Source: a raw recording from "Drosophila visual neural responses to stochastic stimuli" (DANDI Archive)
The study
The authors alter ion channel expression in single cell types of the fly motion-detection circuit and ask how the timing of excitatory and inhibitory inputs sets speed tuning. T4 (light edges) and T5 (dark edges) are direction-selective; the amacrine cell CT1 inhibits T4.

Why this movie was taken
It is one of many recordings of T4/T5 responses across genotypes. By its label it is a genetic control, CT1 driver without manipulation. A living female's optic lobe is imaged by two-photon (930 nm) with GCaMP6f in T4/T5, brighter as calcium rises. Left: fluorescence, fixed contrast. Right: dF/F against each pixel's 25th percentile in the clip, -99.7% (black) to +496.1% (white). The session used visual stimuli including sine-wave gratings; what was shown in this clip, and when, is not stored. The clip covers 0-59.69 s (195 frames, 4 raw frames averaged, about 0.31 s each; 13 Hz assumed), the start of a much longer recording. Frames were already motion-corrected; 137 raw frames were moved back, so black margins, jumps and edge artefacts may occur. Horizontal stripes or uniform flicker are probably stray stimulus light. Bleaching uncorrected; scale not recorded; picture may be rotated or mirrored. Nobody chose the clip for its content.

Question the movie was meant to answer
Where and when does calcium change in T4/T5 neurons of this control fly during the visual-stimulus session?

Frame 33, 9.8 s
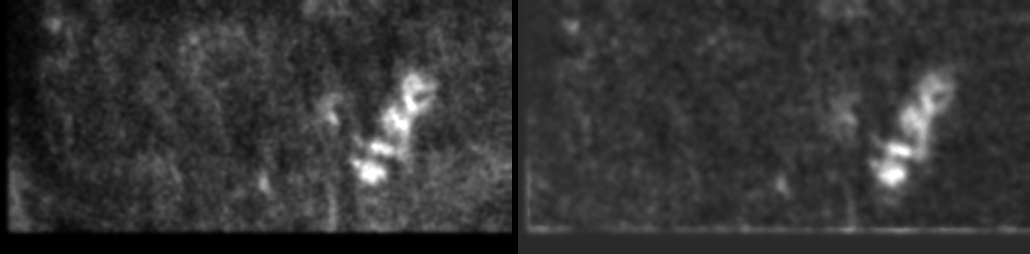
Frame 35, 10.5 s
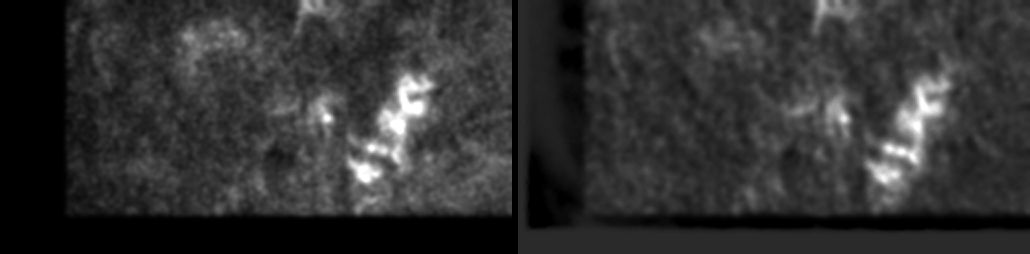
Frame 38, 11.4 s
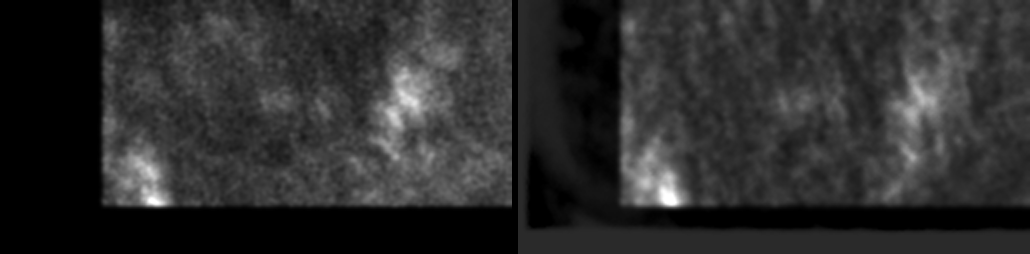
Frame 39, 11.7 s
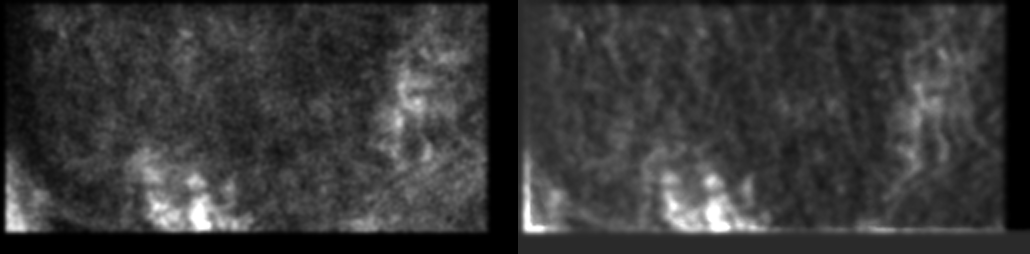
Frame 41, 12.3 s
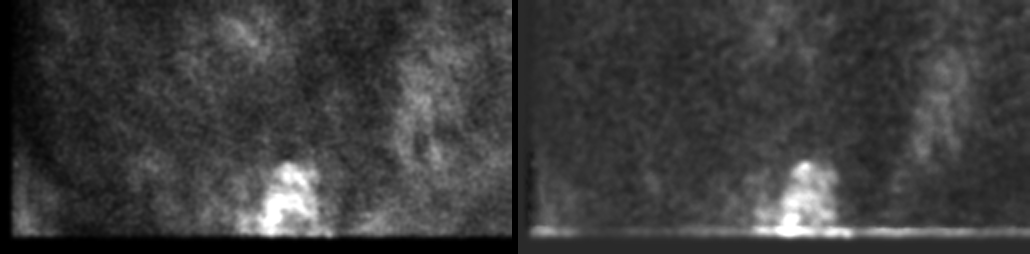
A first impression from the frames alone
Responses beside the dense band come before the waves that run toward the band and after the waves that run away from it. Frames: the chain beside the band is active at 8.9-11.4 s and the hooked process at 21.8-22.2 s, each about 2 s before a wave starts at the far margin and runs toward the band. After the two waves running away from the band, neurites beside it light up again: a forked process where the chain lay at 38.2-38.8 s, and a fork plus beaded ring at 49.2-51 s. The order is mirrored in time when wave direction reverses. A single retinotopic map predicts the opposite, with neurites beside the band responding last to a toward-band edge and first to an away edge. Established: T4/T5 neurites occupy several neuropils, and the inner optic chiasm inverts one map axis between medulla and lobula complex. Inference: these neurites may see a part of the visual field beyond the far end of the arc, for example in another neuropil or a reversed map, or the stimulus may have had an extra phase in another direction. Weak points: the shapes beside the band differ between episodes, so they may not be the same cells, and a patch near the chain is also raised at 35.4-35.7 s, during the third wave.

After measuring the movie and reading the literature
Extra responses before or after edge sweeps
In one fly, motion-detector fibres beside one end of the imaged map lit up about two seconds before activity waves coming toward them and about two seconds after waves leaving them, and some of these spots also lit up with the wave itself, so the order is not simply reversed.

T4 and T5 neurons tile the visual field in order, so an edge should send one orderly wave along the map. The first reader saw neurites beside a dense band light up before waves coming toward them and after waves leaving them, the reverse of a single map's prediction.

What could not be tested comes first: there is no stimulus log, receptive-field map or cell identity, each sweep was shown once, and regions were drawn after the events were seen.

The timing is there in one fly. In 4 of 4 sweeps, and 15 of 20 region-sweeps, band-side regions respond outside the arc's wave: at about 9.5, 22.0-22.5, 38.1 and 49.1-49.9 s, against arc waves at 11.2-12.6, 23.5-24.8, 33.9-35.5 and 46.3-47.5 s. The chain starts before any image jump and returns in unshifted frames at 57.6 s with the same shape (r=0.93, null 0.32).

The order is not simply inverted. The hook also responds with the wave in 4 of 4 sweeps, the fork and lower chain in 3 of 4, as one map predicts; the top of the chain does not (0 of 4). Both responses appear in the same region and sweep in 7 of 20 cases, so for those the finding is an additional response, 2.5-3.4 s from the wave.

The mirror with direction is only partial. Of ten region-pairs, six have both members; two (hook, fork) match the arc's sum within 0.4 s and four, all in the chain, miss by 1.1-1.3 s. Pooled block correlations did not show a mirror.

The other movies share the wave schedule, and background light rises around waves 1 and 3 and falls around 2 and 4, consistent with light and dark edges in two directions. The full four-sweep pattern appears in 0 of 5 other movies and half of it in 1 of 5; an early light response appears in 4 of 5, not confined to the band side, so part of the chain's response may be an onset effect.

The likeliest account, at about 45%, is an edge that also crosses a part of the screen outside the imaged arc, answered by some band-side neurites. Onset or offset transients and a second image of the edge remain open. A reversed map of the same strip is disfavoured, because the extra responses lie outside the arc's transit. Frame averaging is too short to create the offset, but a single plane cannot separate overlapping neurites.

The source paper could not be opened. Retinotopic T4/T5 edge responses (PMC8769539) and the chiasm inversion (PMC6797552) are published. What is left is an unexplained extra response in one fly. The full recording with its log would decide.

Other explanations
1. Epoch start/end transients or an added stimulus phase (25%). For: early light response in 4 of 5 other movies, across many columns at once in rec_15983109; the hook shape recurs at the start of the other dark sweep (r=0.70, null 0.57, weak); the chain's mirror error. Against: hook and fork mirror within 0.4 s (2 of 6 pairs); late responses need separate end transients.
2. A second view of the edge, by reflection or a second edge, seen by the same cells (15%). For: hook lags 2.89 and 2.92 s. Against: mid-arc regions are dominated by one peak per sweep, though x200-low and x280 show smaller extra bumps; chain and first-wave patterns differ (r=0.25, null 0.21).
3. Reversed map of the same strip, e.g. lobula via the inner chiasm (7%). Against: it predicts responses inside the arc's time window; they lie outside. The chain is strong in light sweeps, unlike T5 dendrites.
4. Image motion, focus shift or the fly's own movement (8%). For: jumps accompany several episodes. Against: four of the responses occur without a jump; shape repeat r=0.93. Behaviour was not recorded, so movement-linked activity is untested.

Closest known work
Nearest opened: PMC8769539 (passages): GCaMP6f in T4/T5 axon terminals, ON and OFF moving edges, receptive fields mapped, retinotopic layers, subtypes overlapping in visual space. Same: cells, indicator, edges, retinotopy. Left as new: only an unexplained extra response beside the band in one fly; the passages read do not mention neighbours answering to far-apart parts of one edge's path.
PMC6797552 (opened, passages): antero-posterior axis inverts between medulla and lobula; medulla-lobula plate axons do not cross. Anatomy behind the reversed-map idea.
PMC5047565 (opened, passages): topographic T4/T5 terminal responses to motion in eight directions; no edge-timing order seen.
PMC13211874 (opened, passages): control T4/T5 hardly respond to full-field flashes, which weakens a pure flash account.
PMC12488493 and PMC10614863 (search abstracts only, not opened): T4 preferred-direction map; tangential neuron survey.

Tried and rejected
Block-wise correlation of forward and backward peak times: did not support a mirror over all blocks (r=-0.07 light, 0.43 dark in main; other flies -0.82 to 0.25), probably because double-peaked blocks mix two responses; replaced afterwards by half-rise sums per region, a post hoc choice. Active area in fixed early/late windows: wave tails and jumps contaminate it (main also 13.7% and 8.4% in the late-forward windows, where the first reader's rule predicts none), so not used as evidence. Stray-light ramp fits: main and rec_15982456 unusable, others vary by seconds. A check: lags of 4-7 s in other flies are read as unrelated. A top blob at 42.5 s fits no sweep.
Data processing: 4-frame averaging limits timing to about 0.3 s and cannot make a 1.5-3 s offset; motion correction blanks the left margin in several episodes, so early arc activity at the far margin could be hidden there; timings come from the fluorescence panel, not the dF/F display; a single plane cannot tell overlapping neurites at different depths apart; the 60 s excerpt gives one presentation per sweep.

